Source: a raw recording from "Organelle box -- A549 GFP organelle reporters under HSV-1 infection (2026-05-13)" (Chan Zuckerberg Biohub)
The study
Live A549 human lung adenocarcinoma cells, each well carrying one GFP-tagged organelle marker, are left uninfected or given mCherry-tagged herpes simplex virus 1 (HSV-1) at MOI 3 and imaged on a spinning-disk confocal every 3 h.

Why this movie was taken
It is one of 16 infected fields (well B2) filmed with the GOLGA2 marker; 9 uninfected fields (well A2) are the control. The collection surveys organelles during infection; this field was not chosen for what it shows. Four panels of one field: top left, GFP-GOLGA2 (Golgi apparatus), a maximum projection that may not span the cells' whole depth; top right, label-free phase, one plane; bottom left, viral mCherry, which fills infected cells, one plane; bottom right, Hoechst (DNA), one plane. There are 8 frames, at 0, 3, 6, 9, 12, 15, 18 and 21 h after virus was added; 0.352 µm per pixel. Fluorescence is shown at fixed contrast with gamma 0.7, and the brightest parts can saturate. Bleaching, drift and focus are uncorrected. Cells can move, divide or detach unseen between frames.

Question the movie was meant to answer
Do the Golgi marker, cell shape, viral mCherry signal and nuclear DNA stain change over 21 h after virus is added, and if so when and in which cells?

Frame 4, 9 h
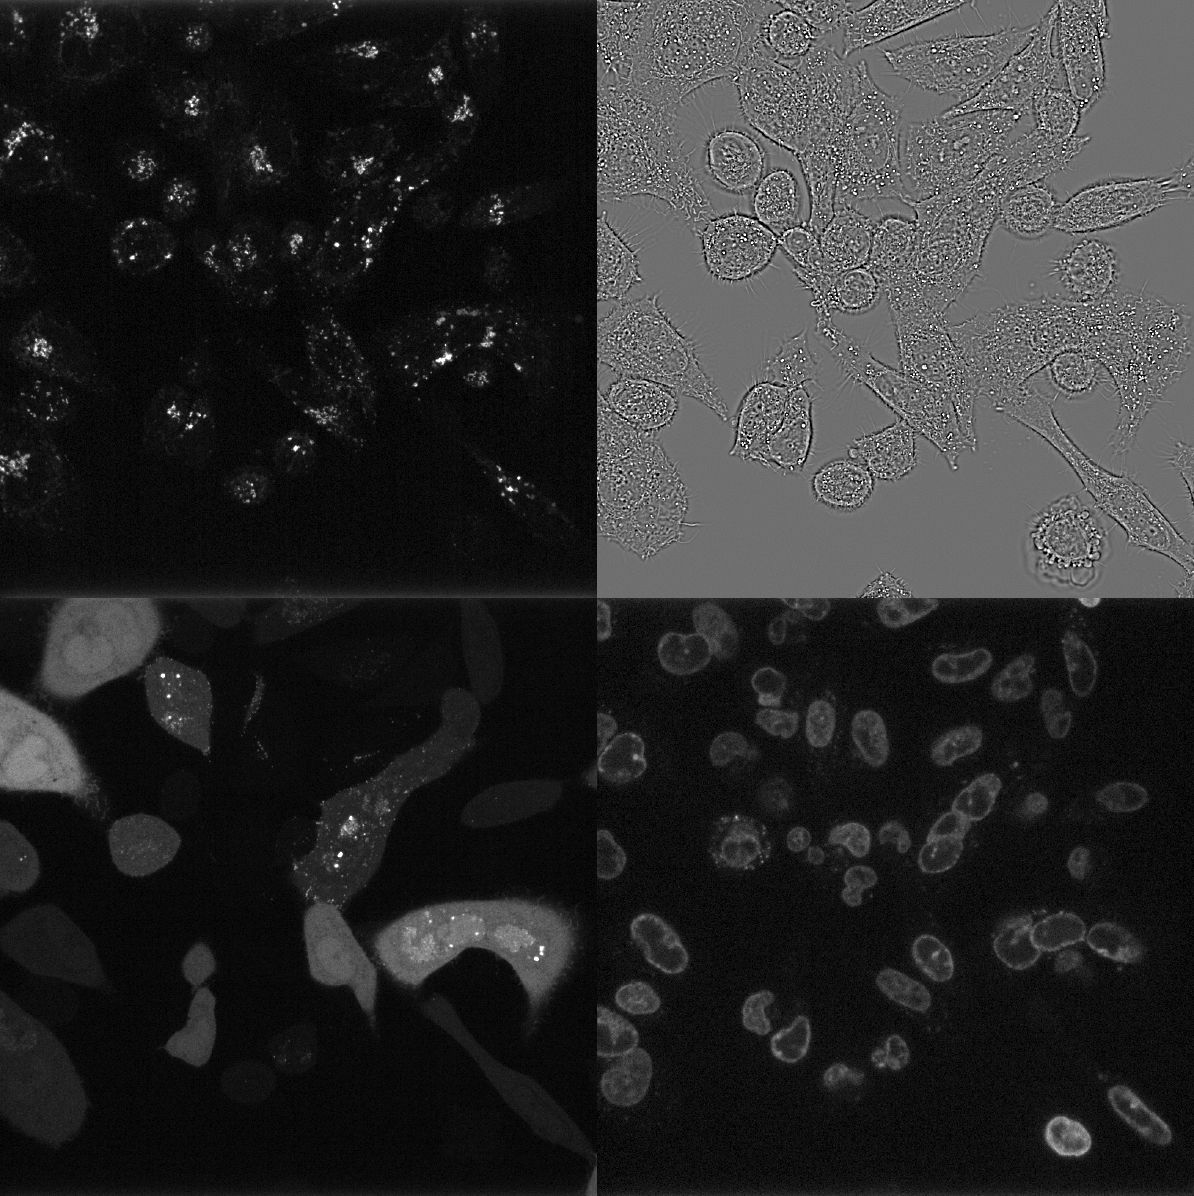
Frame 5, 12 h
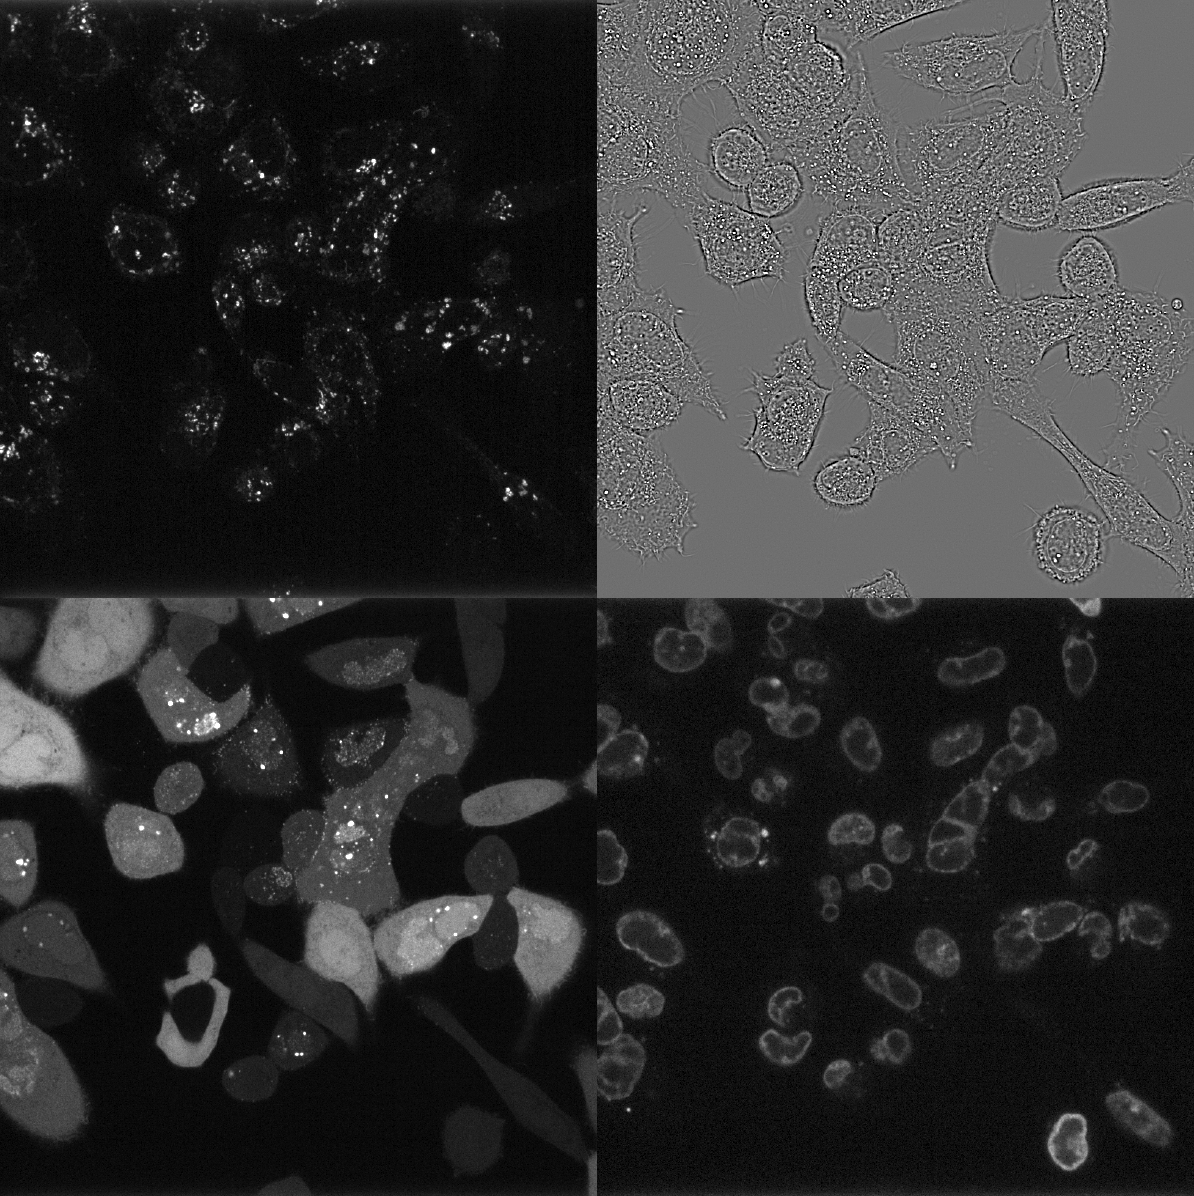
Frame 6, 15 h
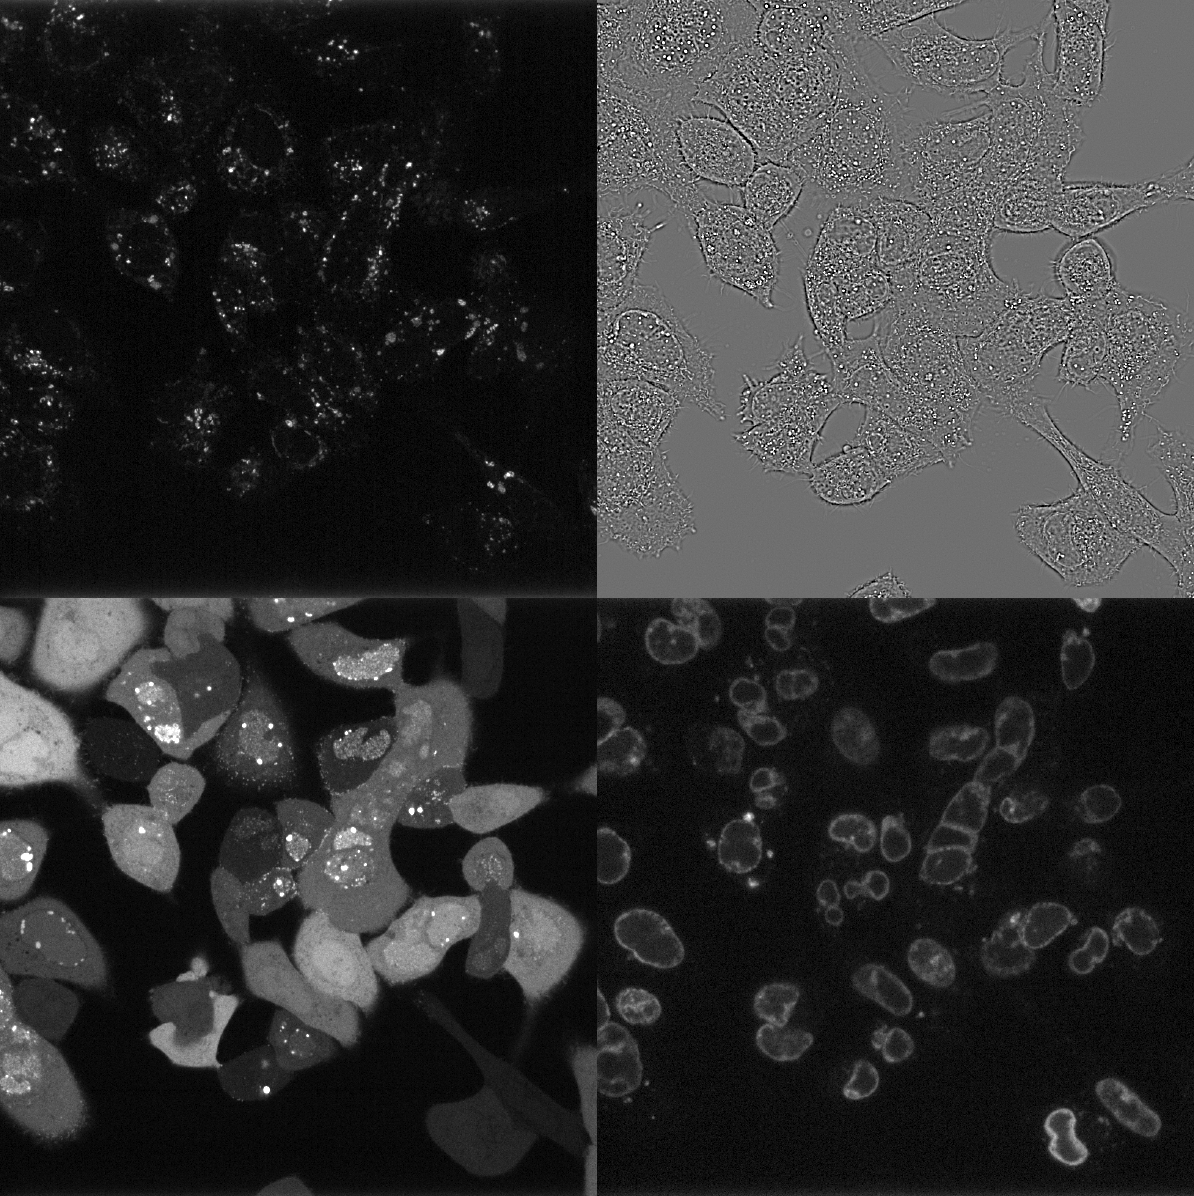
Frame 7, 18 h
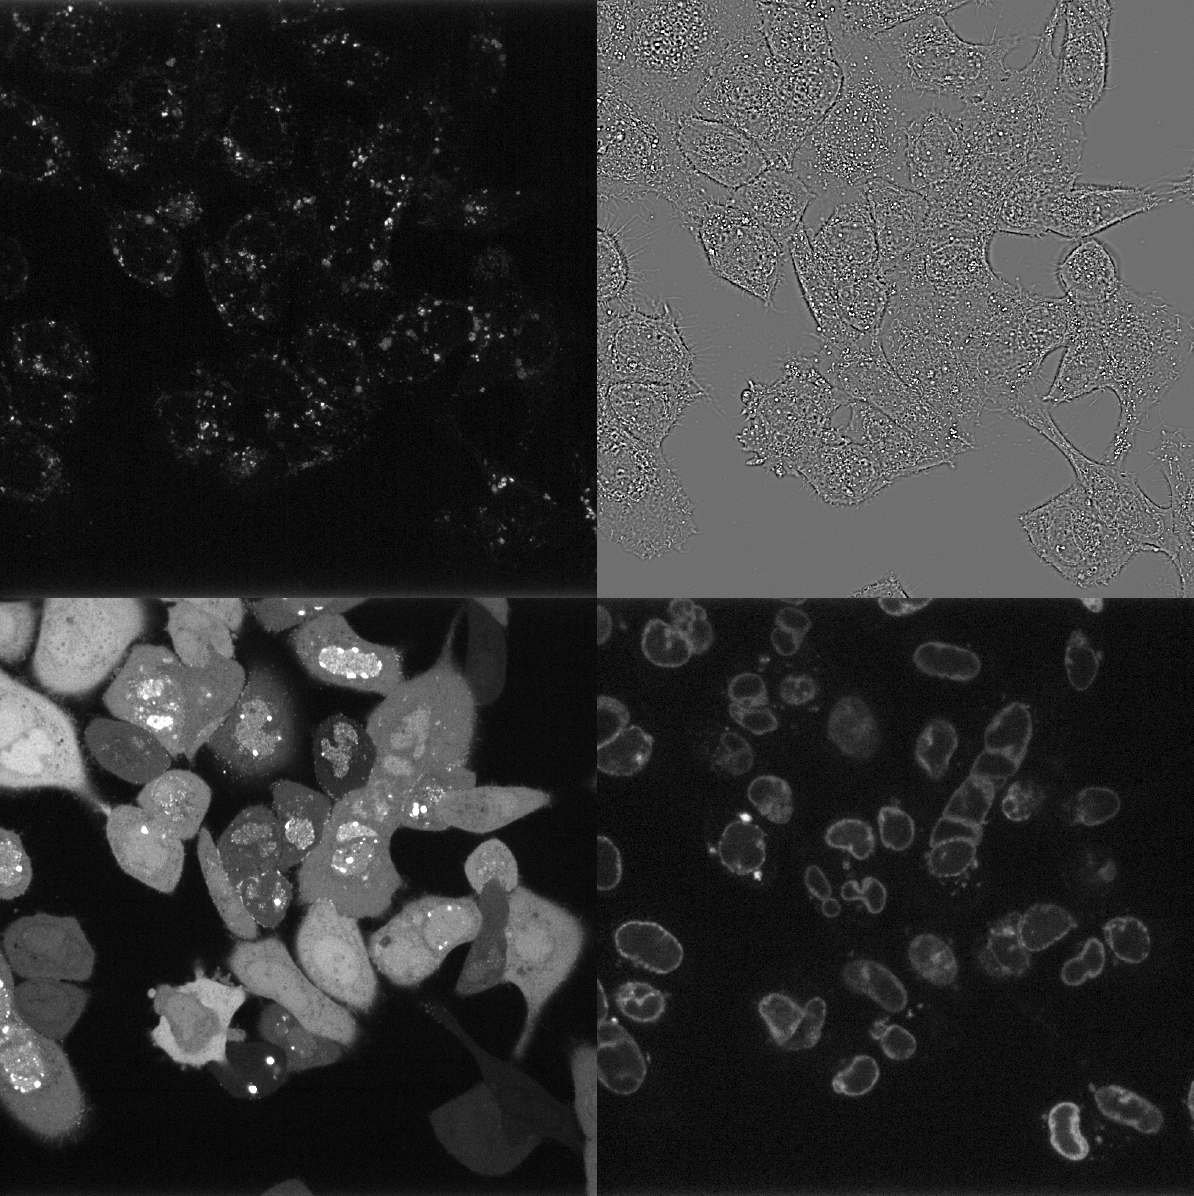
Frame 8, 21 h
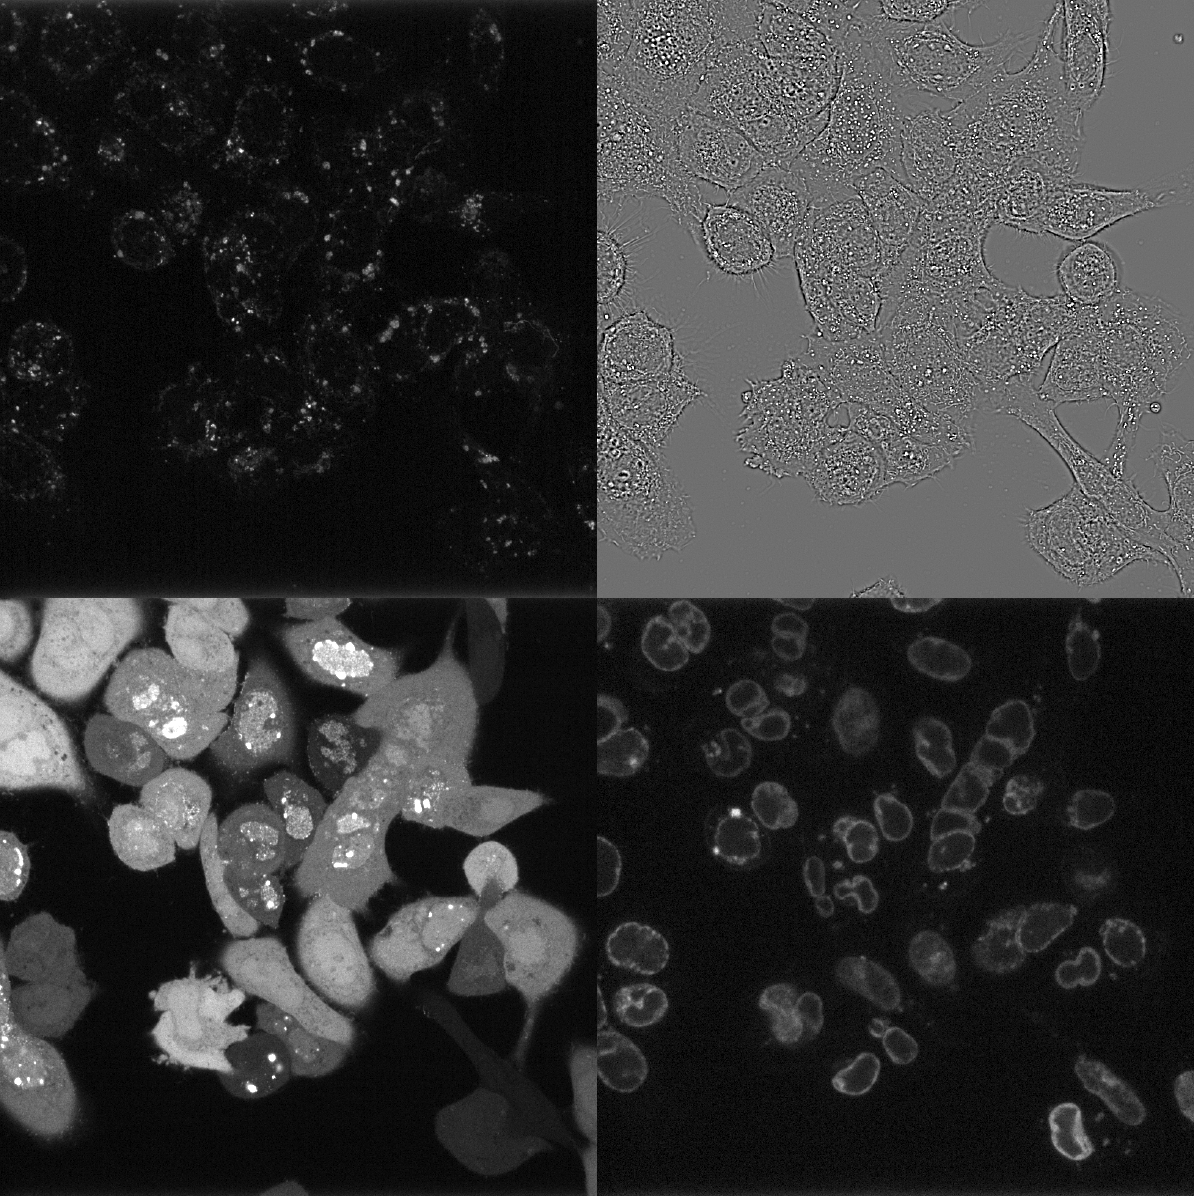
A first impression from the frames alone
The syncytium takes in dark, compact-Golgi neighbours by 12 h, then largely stops although many infected cells touch it. Seen: the row grows from about three to five nuclei between 9 and 12 h as two neighbours with compact Golgis disappear as separate cells. From 15 to 21 h several positive cells press against the body and mostly keep their borders; there is only one uncertain recruit. Established: HSV-1 glycoprotein D binds entry receptors such as nectin-1, and infected cells can lose available receptor. Inference: fusion may require a partner still displaying receptor, so the body stops growing when all its neighbours are infected. This would account for both growth and arrest, but the dark cell in the lower wrapped pair did not fuse, so receptor availability cannot be the whole rule.

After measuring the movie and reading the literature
Virus-driven cell fusion happens early, then nearly stops
In a herpes-infected field a fused giant cell gathered about five nuclei by 12 hours and then almost stopped growing, but a neighbour being dark did not predict joining: of 15 dark neighbours picked by hand in four fields from 9 hours on, one clearly fused, nine stayed separate and five could not be decided.

Tests that would prove the cause cannot be run here: no receptor, viral glycoprotein or membrane is labelled, frames are 3 h apart, and dark versus bright partners cannot be compared properly with three bright ones.

Herpes simplex virus can merge infected cells with neighbours. The first reader saw a central body gain nuclei between 9 and 12 h, then largely stop, and proposed that fusion needs partners still showing entry receptor, so that it ends when all neighbours are infected.

The growth and near-arrest are seen. Chained nuclei go from three at 9 h to five at 12 h and stay five to 21 h. Two details change. One of the two recruits already carried nearly the body's mCherry at 9 h with its Golgi still compact; the other was dark. And much of the growth came before 9 h from one faint founder.

The rule by colour does not hold as stated. Of four dark cells scored against this body at 9 h, one joined by 12 h, two kept sharp borders to 21 h, and one, the round cell, is undecided. Cells elsewhere become equally bright while a border is still visible, so equal brightness alone is not fusion.

Across four fields, nine cells joined positive bodies between 6 and 9 h, seven of them dark at 6 h, while four dark neighbours did not. From 9 h on, one of 15 initially dark neighbours clearly fused, nine stayed bounded and five are undecided; none of three brighter ones clearly joined, though one was no longer touching. B_2_15 shows a five-nucleus body from 9 to 21 h and B_2_9 a three-nucleus body; B_2_0 cannot be scored late. Two controls show no growing row.

This favours an early window, mostly closed by 9-12 h, at about even odds. The early joiners were found by looking back from fused bodies, contact at 6 h is hard to see, and if all five undecided cells fused the contrast would shrink to 6 of 15. The fields come from one well, scoring was not blind, and single-plane images let overlap pass for fusion.

Receptor loss may still be the cause: in keratinocytes surface nectin-1 is gone by 8 h, and at MOI 3 most dark cells should already be infected (inference). Decline of the fusing body or poor contact fits too. Published work already ties HSV fusion to partner infection state, with opposite preferences for different viral alleles; the strain here is not stated. What is left as new is the timing of individual contacts in A549. Labelled nectin-1 and membranes, imaged every few minutes from 5 to 12 h, with fresh uninfected cells added at 15 h, would decide it.

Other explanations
1. First reader's rule by colour (dark partner needed; arrest when all neighbours are infected). For: 7 of 9 early joiners and the one later joiner were dark. Against: nearly all cells are dark at 6 h, so this discriminates little; 9 of 15 later dark contacts and 4 early dark neighbours stayed out. About 15% as stated. The version about true receptor level is untested.
2. The fusing body loses capacity (fusion machinery, toxicity, lost motility). For: it stops against dark and bright alike. Against: no direct test. About 25%.
3. Contact geometry. For: several non-joining cells are rounded or cupped. Against: the flat side cell is broadly apposed and stays out. About 20%.
4. No real window: 3 h sampling, easier recognition of early joiners and five undecided late cells. About 25%.
5. Main row is only crowded single cells. Against: chained nuclei, one outline, mixed Golgi fragments, even mCherry. About 5%; photobleaching was not available.
Items 1-3 are causes and overlap in probability with the best explanation.

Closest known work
Nearest, PMC5962101 (opened in part): says gBsyn HSV-1 mutants prefer to fuse with adjacent uninfected cells, while gKsyn and salubrinal-treated wild-type infections prefer infected partners; says infected cells lose nectin-1. Same: partner infection state matters. Differs: population counts in Vero cells, no tracking of single bodies or arrest.
PMC10950026 (opened in part): nectin-1 lost from the surface by 8 h through new gD, excluding superinfection. Differs: keratinocytes, virus entry, no syncytia scored.
PMC4810564 (opened in part): gD-independent superinfection exclusion. Differs: virus entry, not cell fusion.
PMC8472851 (opened in part): review of HSV fusion proteins; passages read give no growth arrest.
PMC9241892, PMC10892784, PMC1779275: abstracts only.
Left as new: only the time-resolved fate of individual contacts in A549. The search covers titles and abstracts of open papers.

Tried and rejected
Equal mCherry or a small step as proof of fusion: rejected. The visibly bordered lower cell gave only 0.25 at 21 h, near the two valid within-body controls (0.21, 0.22), and an unfused B_2_15 pair gave 0.15 at 9 h; the test misses borders between near-equal cells. A large step is informative only when both ends lie in touching cells: the profiles "within M body" and "within O4 top" left the cells and are invalid; O3 right crossed a gap (minimum 3); M14 dipped to 31, so I moved it from separate to undecided; the B_2_0 spindle profile also crossed dark space and stays undecided. Misplaced windows in checks (body mid 21 h, side cell 18 h, "round 18 b") were not used. Phase registration before 9 h failed.
My earlier draft said 10 of 15 stayed separate; corrected to 9.
Imaging limits: mCherry and Hoechst are single planes, so overlap and a cell leaving the plane can imitate fusion or a border. GFP is a maximum projection, so Golgi fragments from overlapping cells can look mixed. Gamma was inverted before ratios were taken. Averaging over 7-11 px windows cannot create the multi-fold differences, but can hide thin borders. The single field excerpt and selected contacts can bias the counts.

